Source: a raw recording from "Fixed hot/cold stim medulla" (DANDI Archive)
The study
The authors image live larval zebrafish while the water flowing past them is warmed and cooled, and ask how medulla neurons represent hot and cold.

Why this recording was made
It is one of many; planes were recorded one after another, each with its own run of the temperature sequence. It was not chosen for what it shows and may be uneventful. Fish 91, 6 days old, nac -/-, Elavl3-H2B:GCaMP6s; plane index 7, aimed at the medulla, may include neighbouring regions. Each small spot is a neuronal nucleus, brighter when its neuron is active. One grey panel, 0-1068 s, 171 frames, each averaging 15 raw frames (6.3 s), so faster changes are blurred. Pixels 0.893 µm; fixed contrast, gamma 0.75, light smoothing; no motion or bleaching correction, so focus may drift. Orientation may be rotated or mirrored. Approximate water temperature: near 24.7 °C to 29 s; down to 19.6 by 80; 24.4 by 109; 29.4 by 170; 28.5 by 197; 32.3 by 226, held to 312; 19.7 by 418; 18.4 by 499; 24.2 by 548; held to 628; 30.7 by 669, held to 739; 25.8 by 816; 24.5 by 871; 19.3 by 925; near 18.7 to 972; 27.1 by 1014; 25.5 by 1054; 27.7 at the end.

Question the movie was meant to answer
Does nuclear fluorescence change with water temperature in this plane, and if so where and when?

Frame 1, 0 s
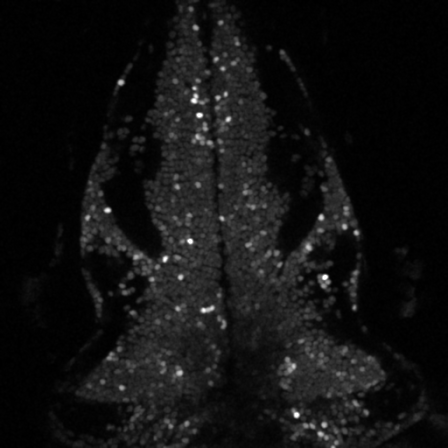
The larval hindbrain lies in a horizontal optical section: two halves packed with neuronal nuclei meet along the midline, narrowing at one end toward what is probably the caudal medulla and spinal cord. At the other end the wing-shaped cell masses are probably cerebellum, with likely midbrain tectum beyond. The nucleus-poor dark areas flanking the medulla are mostly neuropil, where axons and dendrites meet, because H2B confines GCaMP6s to nuclei.

When a neuron fires, calcium enters the cell and spreads to the nucleus, where the sensor brightens, then fades over seconds. In other larval zebrafish work, trigeminal sensory neurons carry heat information from the head into the hindbrain, where circuits extract temperature level and direction of change to adjust swimming. Here cooling and warming water will test whether medulla cells favour cold, heat or the transitions.

The brain is now near 24.7 °C, before the first cooling. Most nuclei share a low, even signal, while scattered ones are bright, including paramedian clusters in the caudal medulla, a short row beside the midline farther rostrally and a group at the medial edge of one wing. These cells may be spontaneously active, or simply carry more sensor; one frame cannot separate the two, nor show any temperature tuning.

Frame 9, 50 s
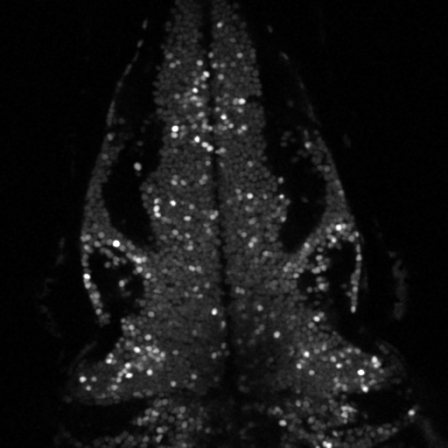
Neurons on both sides of the hindbrain become more active as the water starts to cool, most clearly in the probable cerebellar wings. Few wing nuclei stand out just before cooling. A few brighten around its onset, and by 44-50 s, with the water roughly 22-23 °C, many are bright on both sides. Nuclei in the lateral cell bands, along the medulla's lateral edge and in the paramedian caudal medulla also brighten, while most neighbours stay dim.

This selectivity argues against a uniform temperature effect on the sensor. The wing cells could be granule cells receiving cold-related or movement-related input through mossy fibres; one cooling ramp cannot separate cold, falling temperature, arousal or swimming.

The focal plane shifted during the first 20 s or so, so the loss of the early midline row and medial wing group need not mean silencing. The anatomy then holds nearly steady from 25 s, making the later rise more convincing as activity.

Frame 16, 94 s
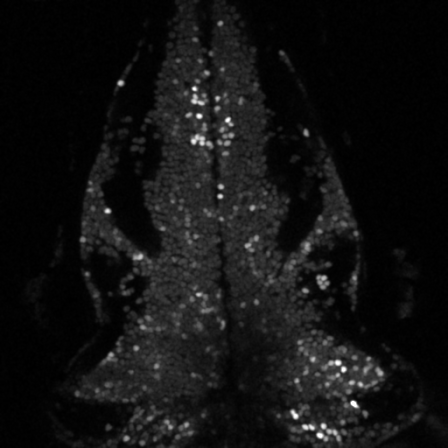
Medulla neurons build up activity through the cooling, then many fade soon after the water starts to rewarm. From 57 to 75 s, paired groups midway along the medulla, lateral-band nuclei and a compact cluster in one side's neuropil brighten progressively. Most peak around 75-82 s, near the 19.6 °C minimum. By 94 s the mid-medulla groups have largely dimmed and the neuropil cluster has partly faded, while paramedian caudal clusters remain bright on both sides.

The gradual rise fits input that builds with cold or continued cooling. At 94 s the water is near 22 °C, roughly as at 50 s, yet mid-medulla activity is lower, hinting that direction of change matters as well as temperature. Persistent caudal cells may receive longer-lasting drive, or their nuclear calcium may clear slowly.

The plane shifts again after 75 s, so these losses are uncertain, especially the one-sided dimming of a cerebellar wing. The earlier rise, with anatomy steadier, is stronger evidence.

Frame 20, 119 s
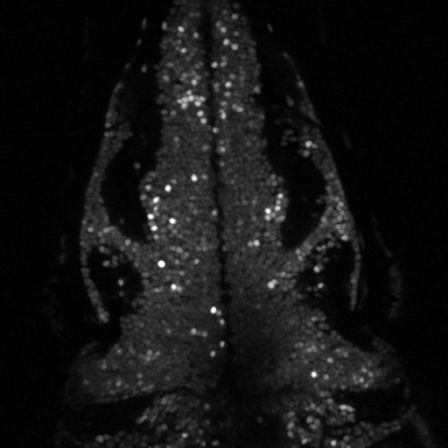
Lateral medulla neurons come into view and probably become more active after the water has rewarmed and levelled off near 24.5 °C, roughly its starting temperature. Between 113 and 119 s, nuclei along the lateral margin of the medulla, next to the neuropil, brighten on both sides, together with scattered cells medial and rostral to them and many in the caudal medulla. Most neighbours stay dim.

Part of this is a change of depth: the plane moves steadily from about 101 to 126 s, and margin signal climbs with it. A brief real response remains likely, because margin nuclei nearly double in the single step to 119 s and the medulla as a whole brightens by about a fifth in that frame, then partly relaxes at 126 s while the plane goes on settling.

Warming began more than 30 s earlier and ended near 109 s, so the cells are not simply following the rise in temperature. A delayed response to rewarming, or a swim or arousal burst, fits better.

From 94 to 101 s, with anatomy steady, the paramedian caudal and mid-medulla groups fade further, supporting decay of the cold-phase activity. The lost neuropil cluster and dimmer cerebellar wing may simply have left focus.

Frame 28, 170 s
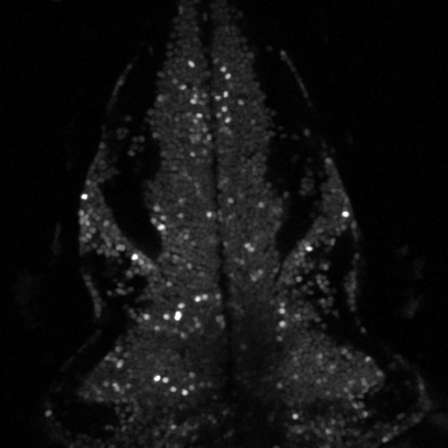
Lateral medulla cells stay active while the water is held near 24.5 °C, then a probable movement recruits the region again as heating begins. From 126 to 138 s, at steady depth and temperature, the margin nuclei on one side lose about a sixth of their signal and those on the other hold. This slow, partial decline shows neither a brief burst nor an obvious temperature signal; ongoing activity at a neutral temperature fits. Paramedian caudal neurons hold or brighten near the midline over the same period.

At 144 s, seconds after warming starts, the fish probably moves, since the nuclei smear along the body axis. The lateral margins are bright on both sides in that blurred frame, which favours motor- or arousal-related input, perhaps with the first warming prompting the movement, although movement also mixes depths. By 151 s margin nuclei are dimmer than before the movement, but the plane is already leaving them.

The plane then shifts strongly by 163 and 170 s, while the water warms to about 29 °C. The bright rostral hindbrain groups and lateral-band nuclei now seen may be active, but may be newly in focus, so they cannot be assigned to heat.

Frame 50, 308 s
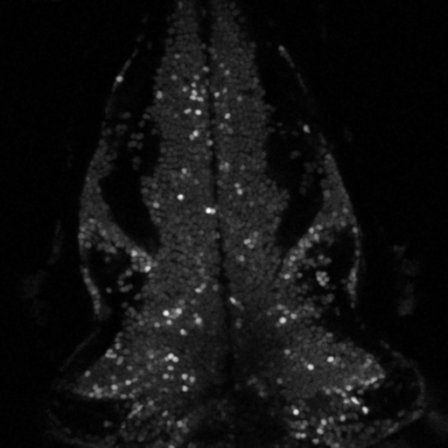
Hindbrain activity keeps reorganising around and during the hot hold near 32 °C, so steady heat alone cannot explain it. As heating ends, many medulla nuclei on both sides are bright, most strongly at 220-226 s, and the signal falls by 239 s at similar depth. Those frames are smeared along the body axis, so heat-evoked movement or arousal is the likeliest cause. A second bilateral burst comes at 289-295 s in unchanging heat: roughly a fifth more medulla signal than at 283 s, mostly gone by 302 s. Repeated bouts of motor activity in hot water would fit; swimming is not measured.

Alongside, from about 289 to 308 s a rostral hindbrain cluster and several cells in the adjacent cerebellar wing brighten on one side. Depth changes by 308 s, but compared with 264-276 s, at better-matched depth, this cluster is still about 30% brighter. Across the midline a few medial rostral cells dim slightly while the lateral group is little changed.

The anterior hindbrain contains a circuit whose two sides alternate to bias turning (PMC4841782). Its switching speeds up with temperature, and turn direction in freely swimming larvae flips at about 0.1-0.6 per second across 18-33 °C (PMC10171858). A one-sided state lasting some 20 s in hot water is slow for that circuit, so the link is doubtful.

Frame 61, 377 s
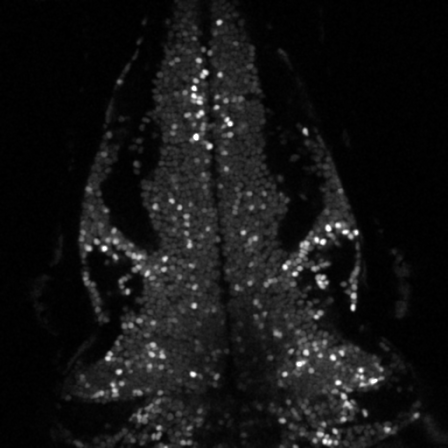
Cooling from the hot hold recruits neurons on both sides of the hindbrain while the water is still warm. From 352 to 377 s, in closely matching anatomy, lateral-band nuclei brighten step by step, along with paramedian caudal neurons and many cells in the cerebellar wings. The rise is stronger in one lateral band, but most medulla neighbours stay dim, so it is not a general effect on the sensor.

Similar regions brightened during the first cooling, when the water fell below 24.7 °C. Now the increase begins near 27 °C and is strong by about 25 °C, close to the starting temperature at which few wing nuclei stood out. This favours input signalling falling temperature, or cold relative to recent heat, over a fixed cold threshold. Movement or arousal remains possible, and the same cells cannot be matched confidently across the two coolings.

The plane shifts between 308 and 333 s, so the rostral clusters' disappearance and the brief brightening of scattered medulla nuclei near 333 s cannot be credited to cooling.

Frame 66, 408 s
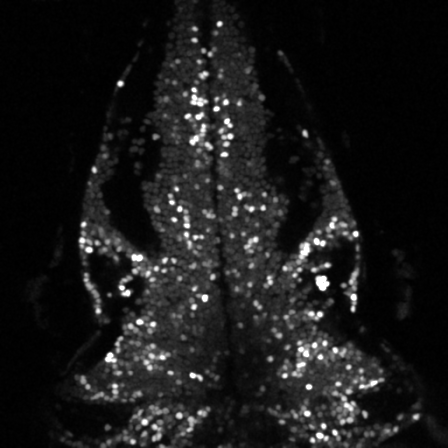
Cooling now drives a broad, mostly bilateral recruitment of hindbrain neurons, as the water falls from about 25 to 21 °C. Paramedian caudal cells, the paired mid-medulla groups and the compact cluster in one side's neuropil brighten step by step, and more cells in the cerebellar wings and probable tectum join them. The cluster changes most, roughly doubling between 377 and 408 s. These medulla groups and the cluster resemble those that rose late in the first cooling, so the response probably recurs. The gradual build-up fits accumulating cold or cooling drive better than a single swim, though slow nuclear calcium also smooths brief bursts.

Timing differs between cells. Several outer lateral-band nuclei that were bright at 377 s have faded on one side, while deeper ones hold or brighten, so that the band as a whole still gains signal; the early cells may adapt or prefer the start of cooling. A single cell near the rostral midline turns on sharply only at 402 s, perhaps recruited by deeper cold or by movement.

The plane drifts only gradually across this interval, with no abrupt shift, so the steady rise in so many regions is well supported; drift could still contribute to the loss of individual band nuclei.

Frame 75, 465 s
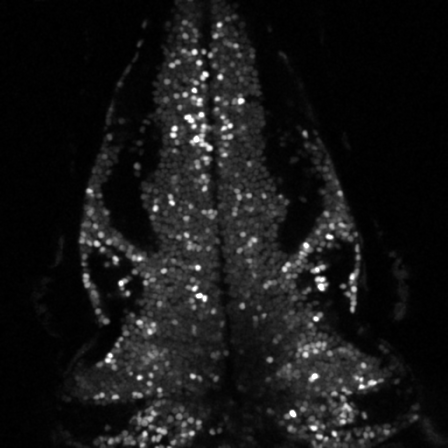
Many cooling-recruited neurons now fade although the water keeps getting colder, so they do not simply report absolute cold. Cooling slows about sevenfold after 418 s, near 19.7 °C. The cerebellar wings, still bright at 415 s, dim step by step from 427 to 452 s on both sides while the anatomy stays closely matched, and the mid-medulla groups weaken too. This fits drive from the rate of cooling, or adaptation; slow nuclear calcium would delay the fall. Since no rewarming has occurred, the similar mid-medulla fading near 94 s need not have required warming.

Other cells persist. Many paramedian caudal neurons stay bright, and the neuropil cluster declines only late. The single rostral midline cell stays on and a neighbour joins by 427 s, more like sustained drive, perhaps from cold itself, than a brief movement response.

A different population switches on at 459 s, some 40 s after the fast cooling ended and near 19 °C. Nuclei scattered through the most caudal medulla on both sides brighten by about 60% in a single step and stay raised at 465 s. The depth is closely matched, so this is probably activity: a threshold for deep cold, slow build-up, or a motor or arousal burst could trigger it.

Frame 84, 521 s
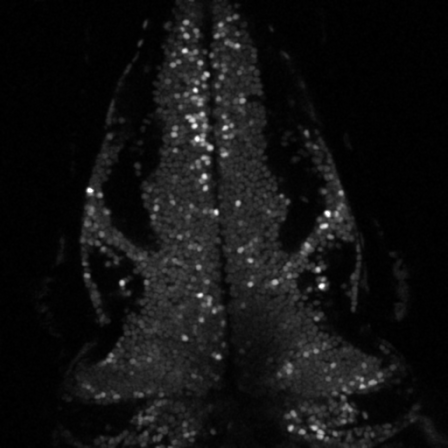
Two kinds of decline are visible here: a slow one while the water is still near its coldest, then a faster one as it rewarms. From about 484 to 503 s, near 18.4-19 °C and in closely matching anatomy, nuclei along the lateral band's outer edge and in one cerebellar wing dim gradually. This continued adaptation, or loss of cooling-rate drive, again argues against a simple report of absolute cold. Over the same period the rostral midline pair, the compact group enclosed by one lateral band and the paramedian caudal neurons stay bright, including the most caudal cells recruited at 459 s, as sustained cold drive would predict.

Between 509 and 521 s, as the water warms from about 19.6 to 21 °C with the anatomy still well matched, all of these populations dim. The midline and enclosed groups lose about a third or more of their signal and the paramedian caudal cells about a quarter, similar to the lateral bands. The cold-phase persistence therefore ends promptly with rewarming in the caudal medulla too, probably as cold drive falls and nuclear calcium clears. A few lateral-band cells stay bright, so the decline is selective.

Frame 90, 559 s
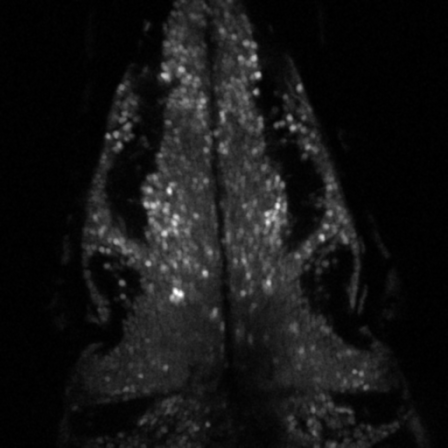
A brief recruitment of hindbrain neurons during rewarming is followed by a probable movement once the temperature has levelled off. From 521 to 534 s, as the water warms from about 21 to 22.5 °C, paramedian caudal neurons weaken and then level off, continuing the loss of cold-phase activity. At 534 s scattered rostral medulla cells, lateral-band nuclei, a small group at one band's inner end and a few cells in the opposite wing brighten, perhaps from warming-related drive or a swim.

The plane shifts by 540 s and keeps drifting, so the lateral-margin nuclei then bright on both sides may be newly in focus. From 547 to 553 s, with depth nearly steady, they change little, which gives no sign of a warming response in them as rewarming ends.

At 559 s, with the water near 24.2 °C, nuclei smear along the body axis and the nuclei along both lateral margins are about twice as bright, as at 144 s, again near 24-25 °C. This strengthens the motor or arousal explanation for that region, although movement also mixes depths within this averaged frame.

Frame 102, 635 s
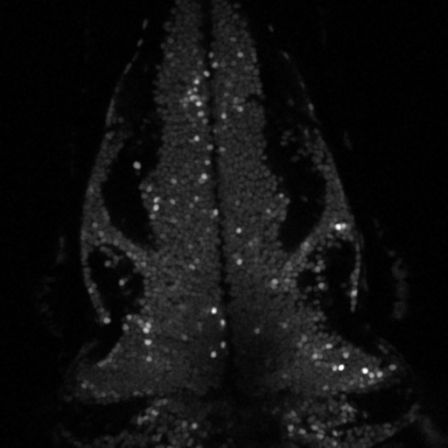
The probable movement leaves a burst of lateral medulla activity that then subsides while the water is held near 24.5 °C, so neither the rise nor the decline needs a temperature change. At 565 s the image is largely sharp again and margin nuclei on both sides are still about twice as bright as before the movement, in broadly similar anatomy. This shows that the 559 s signal was largely genuine activity rather than blur. Roughly half of the excess on one side and a quarter on the other is gone by 572 s, and the remainder declines more slowly to 622 s, suggesting a burst cleared by nuclear calcium followed by firing that winds down. Slow drift in depth contributes late on. Paramedian caudal neurons weaken too, though some bright cells remain at this neutral temperature.

Other cells follow their own courses. A group in one cerebellar wing peaks near 584 s and fades by 609 s, probably spontaneous or motor-related activity. A lateral-band pair and a lone neuropil cell brighten by 597 s and persist, though a slight plane shift could contribute.

At 635 s, just after heating begins and near 25.5 °C, cells in the opposite wing and at the first wing's medial edge brighten in largely matching anatomy. This could be an early response to warming or a swim; one frame cannot decide.

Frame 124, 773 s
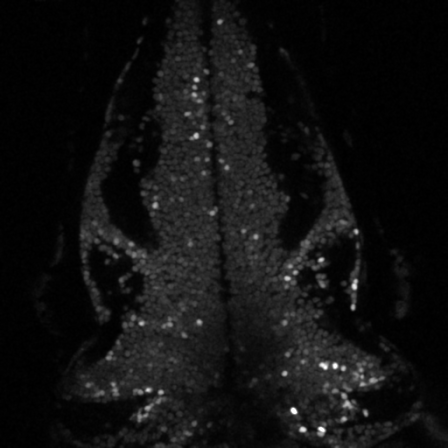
Heating recruits cerebellar wing cells early and transiently, and the medulla then bursts repeatedly through the hot hold. From 635 to 647 s, as the water passes about 26-27 °C, many nuclei in one wing and at the other wing's medial edge brighten in closely matching anatomy, before the plane moves. In the first wing the peak is near 641 s and signal falls while heating continues, so drive from the start of heating with adaptation, or a swim, fits better than a report of heat. The plane shifts by 653-660 s. A rostral hindbrain pair and several inner lateral-band nuclei are bright through 704 s, as sustained heat drive would predict, but their onset is hidden by that shift.

In steady heat near 31 °C, about a third of medulla nuclei on both sides brighten between 685 and 691 s at nearly constant depth, then about half dim by 704 s. Further bilateral rises follow at 716, 729 and 741 s. Such recurring bursts, some with slight smearing along the body axis, suggest bouts of motor or arousal activity rather than a steady heat signal.

By 748 s, about 10 s into cooling and still near 30.5 °C, wing cells brighten again, further favouring falling temperature over a cold threshold. One wing's medial group was already active at 729 s. By 773 s the plane has returned toward its pre-heating depth, leaving the medulla's apparent quieting uncertain.

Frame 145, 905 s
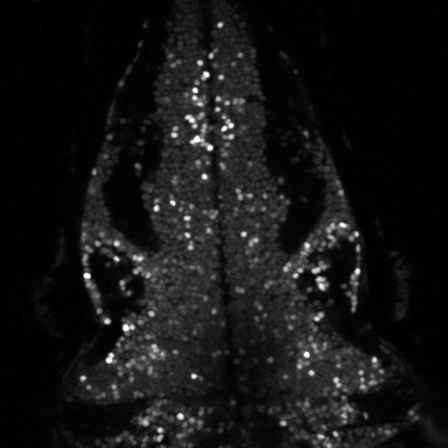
Renewed fast cooling recruits hindbrain neurons on both sides, for the third time in this recording. From 861 to 905 s, in closely matching anatomy, paramedian caudal cells, mid-medulla groups, lateral bands, the compact group enclosed by one band and both cerebellar wings brighten. The rise is modest by 880 s, near 23.6 °C, and strong by 905 s, near 21 °C, while most medulla neighbours stay dim. This recurrence makes cooling drive more likely than chance swimming.

The preceding warm-range cooling had weaker but similar effects. One wing's bright row faded by 792 s, yet other wing nuclei were active in its place, so the wings as a whole stayed raised until about 823 s. One lateral band rose slowly to a peak near 804-817 s. Both then fell by 854 s as cooling slowed, in similar anatomy, although the water was colder. That supports falling temperature as part of the drive; caudal cells persist mainly on one side.

Cooling rate and absolute cold probably act together, but they overlap here: the later ramp is both faster and colder.

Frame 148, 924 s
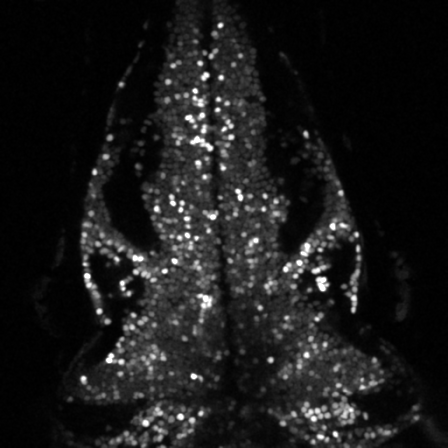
Late in the cooling, the medulla's response abruptly widens. Between 905 and 911 s most bright nuclei change little, but from 911 to 924 s, as the water falls from about 20.6 to 19.4 °C, nearly half of the medulla nuclei on both sides brighten by more than 30%, along with the lateral bands and probable tectum. The caudal and mid-medulla groups were already active, so this is a second, faster recruitment on top of the gradual rise.

A steady ramp alone would not predict this step. Deep cold may cross a threshold, or trigger a swim or arousal; the tissue shows no clear displacement or smearing here, so nothing in these frames shows that the fish moved.

Beside the rostral midline, one cell brightens by 911 s and neighbours join it, forming a one-sided cluster with a thin row trailing toward the cerebellum. A midline cell in this region switched on near 21-22 °C in the second cooling, so cold-recruited drive may recur here, though identity is unproven. Some cells in the opposite wing dim, so recruitment remains selective.

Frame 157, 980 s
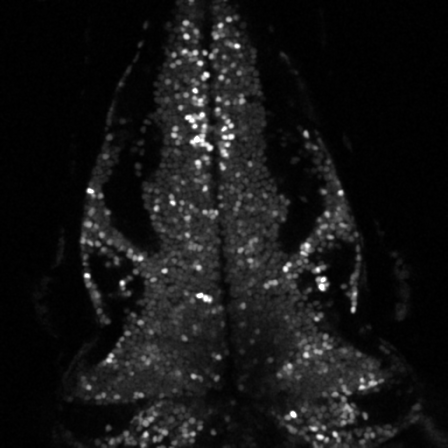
The widespread late-cooling burst dies away while the water stays near 19 °C, leaving persistently active cells and a renewed rise in the caudal medulla. From 924 to 942 s, in closely matching anatomy, many mid-medulla, lateral-band, cerebellar and probable tectal nuclei dim on both sides. This weakens a sustained cold-threshold explanation for them and better fits a swim or arousal burst, adaptation, or loss of cooling-rate drive, with nuclear calcium clearing slowly.

The one-sided rostral midline cluster splits by time course: its trailing row fades by about 942 s, while three adjacent cells stay bright through 980 s. Together with the group enclosed by one lateral band, they repeat the persistence seen in the second cold period, strengthening the case for sustained cold drive.

At 949 s nuclei scattered through the most caudal medulla step up by about half, and they climb further to 974 s. Cells in the same places were recruited at 459 s, also near 19 °C and also tens of seconds after fast cooling ended. The repeat, well before rewarming, suggests a slow or deep-cold drive to this region, though recurring motor activity is not excluded. At 980 s, with the water only at about 19.2 °C, no distinct warming response is evident.

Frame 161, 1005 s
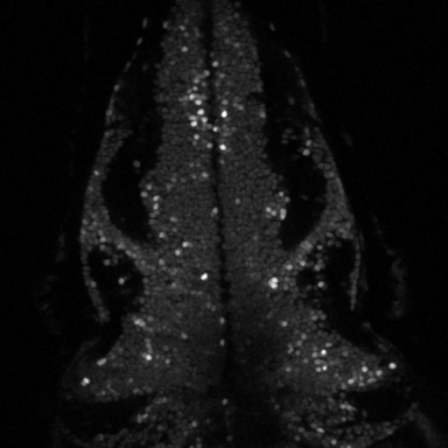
Cold-phase activity collapses as the water rewarms, and a different medulla group becomes active after a probable movement. Between 980 and 986 s, in closely matching anatomy as the water rises from about 19 to 20 °C, lateral-band nuclei, paramedian caudal medulla cells and the rostral midline trio each lose roughly a fifth to a quarter of their signal. The midline, enclosed and caudal groups also weakened at similar temperatures in the second rewarming, supporting cold-dependent drive in those cells.

At 993 s nuclei smear along the body axis, so the fish probably moved. By 999 s, near 23.5 °C, neurons along the medulla's lateral margins are about twice as bright as at 986 s on both sides, with little change in depth, and scattered medial cells and a pair at one band's inner end brighten too. The general medulla signal rises less. Margin activity was also strong after the movement at 559 s in steady water, so movement or arousal is the simpler cause, perhaps prompted by warming.

By 1005 s many scattered cells have faded while some margin cells stay bright, but the plane has shifted, so further loss of caudal and band activity is uncertain.

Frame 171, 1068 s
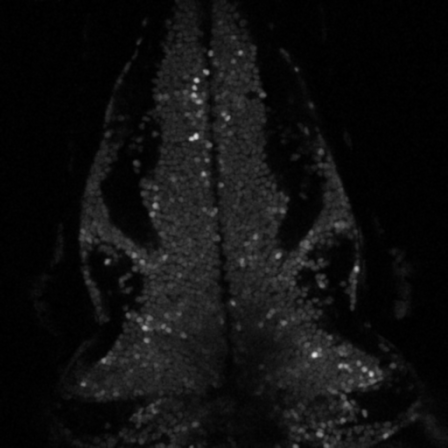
Lateral medulla neurons stay active after the rewarming ends, so a single brief swim now explains them less well. At 1018 s, with the water on a plateau near 27.4 °C, margin nuclei on both sides and many other medulla cells are brighter, though the image is smeared and probably includes movement. By 1024 s the widespread signal has fallen, but margin cells remain bright to 1049 s, through the plateau and into the cooling that starts near 1030 s; one side even gains about a third. Sustained warmth-related drive, or repeated motor activity, could maintain them. Between 1049 and 1055 s many dim, with scattered medial cells and one cerebellar wing, as the water nears 25.5 °C; the plane is also starting to move.

Some paramedian caudal neurons stay bright on both sides from 1024 to 1055 s, so the region is not wholly cold-specific, but its overall signal is only about half of that late in the cold.

At 1068 s the water has rewarmed to 27.7 °C, yet no distinct warming response appears; a plane shift makes the widespread loss uncertain. Across the recording, fluorescence does change with temperature: recruitment during strong cooling is the most repeatable effect, whereas warming responses remain entangled with movement and with depth.

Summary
Water temperature probably reaches hindbrain circuits through trigeminal sensory neurons, as in other larval zebrafish work. Firing raises nuclear calcium, which GCaMP6s reports with a lag of seconds.

Strong cooling recruited selected neurons in the cerebellar wings, lateral bands, mid-medulla and paramedian caudal medulla at about 44-82, 352-415 and 861-924 s, while most medulla neighbours stayed dim. The wings, lateral bands and mid-medulla faded while the water was still cold (427-503 and 924-955 s), which suggests adaptation or sensitivity to cooling rate. A few rostral midline cells, a group enclosed by one lateral band and many caudal medulla cells lasted through the second and third cold periods. Cells at the caudal end joined late, near 19 °C (459 and 949 s). All these persistent groups dimmed on rewarming (509-528 and 980-986 s).

Lateral-margin neurons doubled around a probable movement in steady, near-neutral water (559-565 s) and were also bright with probable movements at 144 and 1018 s. The medulla burst on both sides in hot water (220-226, 289-295 and 691-697 s), so movement, arousal or spontaneous activity also shapes the signal.

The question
Yes for cooling, unsettled for warming. Nuclear fluorescence rises most repeatably in strong cooling: 352-377 s and 861-905 s, both in closely matching anatomy, support this best. The dimmest medulla signal is only about 14% higher at 18-20 than at 30-33 °C, whereas recruited groups rise about 1.4- to 5-fold, so a uniform effect on the sensor cannot explain them. Whole-field fluorescence peaks at the same three coolings at two other depths in this fish and in one other fish. Sustained cold signalling is plausible in the midline, enclosed and caudal groups.

Wing cells brighten early in heating (635-647 s) before the plane moves, but once. Margin activity goes with probable movement, and no distinct warming response appears at 1068 s. Cooling rate and absolute cold overlap, and swimming was not measured. Focal depth tends to follow the temperature sequence: the rewarmed near-neutral and hot periods (113-151, 547-622 and 1011-1055 s; 239-302 and 660-748 s) mostly show different planes from the cold, so cells cannot be followed throughout, and warm-only or cold-only appearance can be a depth effect.

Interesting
1. Cold-recruited cells split into transient and persistent groups, and caudal-end cells switch on late in both long cold periods. The persistent cells may hold a cold-state signal while others report change. Confidence is moderate to high for the repeat, moderate for the cause. Cooling steps of different rates and final temperatures, with volumetric imaging, would separate rate from level; ablating the midline cells would test their role.

2. Lateral-margin neurons double around a probable movement near 24.5 °C (559-565 s), then decline over about a minute without a temperature change. They may carry motor or arousal signals, perhaps triggered by temperature change. Confidence is moderate. Tail recording or fictive swimming, compared with paralysed fish, would test whether they follow swimming or temperature.

3. Bilateral medulla bursts recur in hot water, and after one of them (289-308 s) rostral activity stays raised on one side. The bursts may be heat-driven motor bouts. The one-sided shift is unlikely to be the known turning-bias circuit, whose sides alternate within seconds when warm (PMC10171858). Confidence is low, because depth changes with heat. Depth-corrected imaging with tail recording at several steady temperatures would show whether bursts match bouts.

